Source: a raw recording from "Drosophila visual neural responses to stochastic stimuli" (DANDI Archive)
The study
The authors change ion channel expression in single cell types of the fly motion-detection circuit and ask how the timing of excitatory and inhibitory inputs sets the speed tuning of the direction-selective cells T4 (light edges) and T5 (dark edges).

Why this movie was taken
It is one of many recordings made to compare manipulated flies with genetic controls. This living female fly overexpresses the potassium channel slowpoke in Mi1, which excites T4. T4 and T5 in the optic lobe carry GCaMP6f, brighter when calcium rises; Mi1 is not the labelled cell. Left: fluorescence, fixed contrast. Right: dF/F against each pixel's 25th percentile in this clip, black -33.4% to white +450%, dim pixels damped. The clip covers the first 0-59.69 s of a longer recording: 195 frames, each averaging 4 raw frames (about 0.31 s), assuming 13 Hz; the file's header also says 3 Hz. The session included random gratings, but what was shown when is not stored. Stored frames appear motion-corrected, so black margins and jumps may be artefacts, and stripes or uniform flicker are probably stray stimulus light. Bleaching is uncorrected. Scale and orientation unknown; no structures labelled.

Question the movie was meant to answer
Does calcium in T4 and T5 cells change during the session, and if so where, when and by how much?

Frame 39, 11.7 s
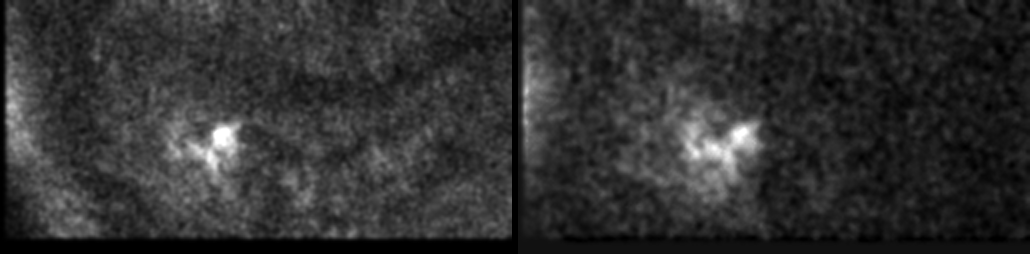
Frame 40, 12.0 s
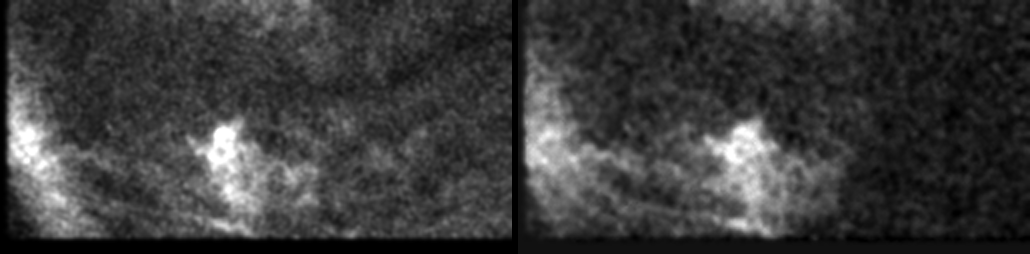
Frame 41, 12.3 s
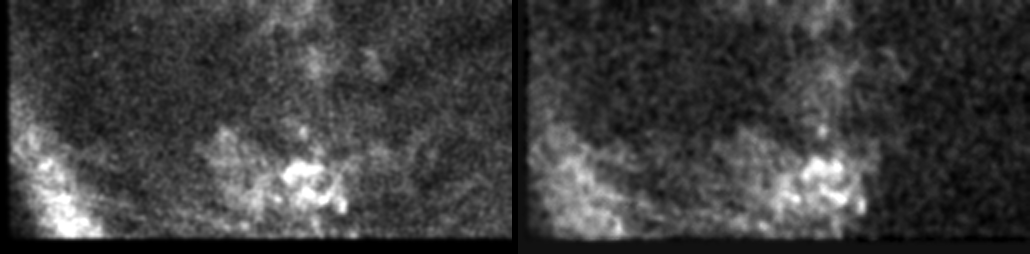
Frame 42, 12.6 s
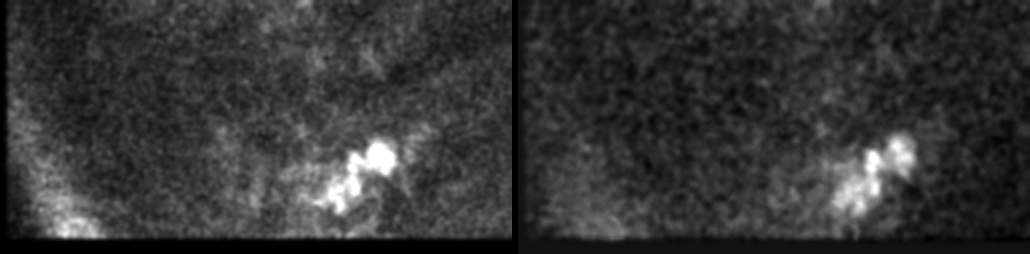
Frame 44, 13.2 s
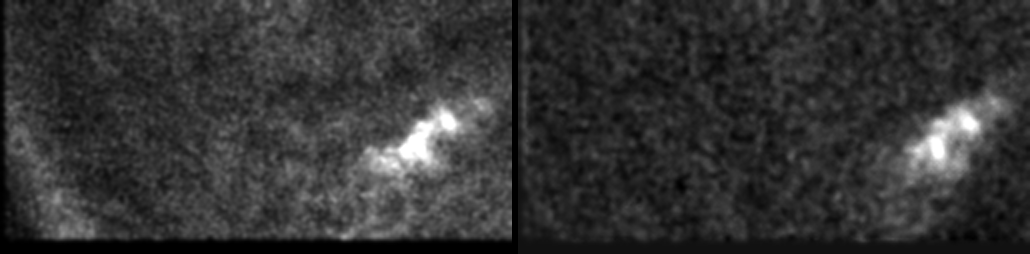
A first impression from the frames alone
The band responds only when background light rises (probable bright edges) and stays nearly silent when it falls. The band brightens strongly along its length at 12.0-12.3 s and 34.5-35.1 s, and its cut-edge end climbs again at 58.8-59.7 s. It stays near baseline at 24.6-25.5 s and 45.8-47.7 s, although the neuropil is swept in those bouts too. Uniform background light rises with the first group and falls with the second. From other work, T4 responds to bright edges with dendrites in medulla layer 10, while T5 responds to dark edges and has no medulla dendrites. The band is therefore probably T4 dendrites, and the neuropil holds terminals of both types. If so, an unlabelled T4/T5 split could be recovered from the stored data, and slowpoke in Mi1 could be read in T4 with T5 as a control in the same fly.

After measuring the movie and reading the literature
Margin band answers bright edges; probably T4 dendrites
In two of six fly recordings, a strip of labelled tissue at the image margin lights up strongly when the scene appears to get brighter and only weakly when it gets darker, as expected if it holds the input branches of the known bright-edge cells (T4), though neither the tissue nor the stimulus is labelled.

What could not be tested comes first: no anatomical label, no stimulus log, no T4-only or T5-only fly, and no control fly with a comparable band. The polarity preference of the band is therefore seen; its identity as T4 dendrites is inferred.

T4 cells collect input in the innermost medulla and signal moving bright edges; T5 cells collect theirs in the lobula and signal dark edges; both end in the lobula plate. In this movie uniform background light steps between two plateaus, about 105 and 152 raw units. In 2 of 2 complete rise bouts the margin band rose by +345 and +405; in 2 of 2 complete fall bouts by +66 and +36. The fifth bout, a rise, is cut short at +105. The neuropil, swept in all four bouts, has a ratio of only 1.7-2.0 against the band's 7.35. Of 158 responsive tiles, 23 were rise-only, all in the left quarter that contains the band.

Processing did not create this: unregistered, unsubtracted data give +427, +473 against +59, +32, and the inner band agrees. Four-frame averaging blurs timing but cannot favour one sign of step. The excerpt matters more: it holds only two complete bouts of each sign, and perfect separation of five bouts has an exact chance of 1 in 10 per fly. Stray light is excluded, since the response travels along the band and decays within about 1.5 s while background stays high.

The pattern is clear in 2 of 6 movies, both Mi1-slo; the second band gave ratio 11.5. A corner in a CT1-driver control is suggestive but noisy, and three movies show no comparable band.

Several measurements cut against the first reading. The band is not silent in fall bouts: its responses exceed quiet noise 7 to 13 times. Fibres linking band and neuropil mostly prefer rises, but one streak gave +140 in a fall bout against +106 in a rise bout. No matching dark-edge T5 dendrite layer appeared. Neuropil bias varies between flies, from 0.92 to 2.4, so bright-edge bias alone does not identify dendrites.

T4 dendrites remain the best reading, about 80% likely, because of the selectivity, the drive by bright edges in both directions and the dark tissue beyond. Indicator in Mi1 terminals is the main rival; the record says Mi1 is not labelled.

This is not new biology. The T4 rule is established (nearest opened: PMC7069908), and splitting T4 from T5 signals by edge polarity is published practice (PMC13211874). The source paper could not be opened. The proposed slowpoke comparison cannot be made from these movies. What is left is a practical aid to annotating unlogged recordings.

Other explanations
1) Mi1 terminals in layer 10 carrying indicator, or another ON cell. For: both clear bands are in Mi1-slo flies. Against: the record says Mi1 is not the labelled cell; a noisy bright-preferring corner in a CT1-driver fly. The fibre argument is weakened by a check. About 0.1.
2) Stray stimulus light. Seen against: band peak hundreds of units, background step about 45; transient while background stays high; travels. <0.01.
3) Motion, registration or margin artefact. Seen against: same result unregistered and in the inner band. It may contribute to the small bout-2 rise. <0.02.
4) Dark edges missing the band's part of visual space, or habituation. Against: neuropil swept in all four bouts, polarities interleave, two directions. Not excluded, because retinotopic matching of band and neuropil was not measured. About 0.04.
5) A lobula or lobula plate layer. T5 dendrites should prefer dark edges; a T4-dominated patch of lobula plate is conceivable. About 0.04.

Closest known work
PMC7069908 (review, passages opened), nearest: T4 links medulla layer 10, and T5 the posterior lobula, to the lobula plate; T4 answers ON edges with little or no OFF response, T5 the reverse (citing Maisak et al. 2013). Same rule; differs in using T4- or T5-specific lines.
PMC13211874 (passages opened): T4/T5 recordings always begin with ON and OFF edges in four directions, and terminals are split by contrast selectivity (threshold 0.5 for receptive-field work). Same polarity split, on terminals.
PMC5582866 (passages opened): same anatomy and polarity; recordings from lobula plate.
PMC8371135 (passages opened): T5 dendrites recorded in lobula.
PMC6797552 (passages opened): T4 and other fibres in the second chiasm; anatomy only.
Left as new: nothing biological; only that an unannotated archive file shows the split and that background light marks polarity.

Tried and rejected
Stray light, motion and margin artefact as causes of the main effect.
Fibres as clean T4 axons: rejected as strong evidence, since one streak answers a fall bout more than a rise bout.
Upper-right patch of rec_15983436 as T5 dendrites: +326 in fall bout 4, only +11 in fall bout 2; not claimed. Fall-only tiles elsewhere are rare: 1 of 158, 1 of 117, 0 of 144, 0 of 156, 0 of 135, 2 of 166.
Small ON-preferring strips in controls: rec_15983081 strip +60, +436 against +9, +49; rec_15982775 lower fibres +404, +40 against +80, +33; inconsistent between bouts, not counted.
Neuropil polarity varies between flies: whole-neuropil ratio 2.3-2.4 in rec_15982775, 0.92 in rec_15983084, so a rise bias alone does not identify dendrites.
Slowpoke effect: untestable, no control has a comparable band.
A check failed on a library argument (redone as 23); a check stopped at a NaN in the fourth movie (completed in 33).

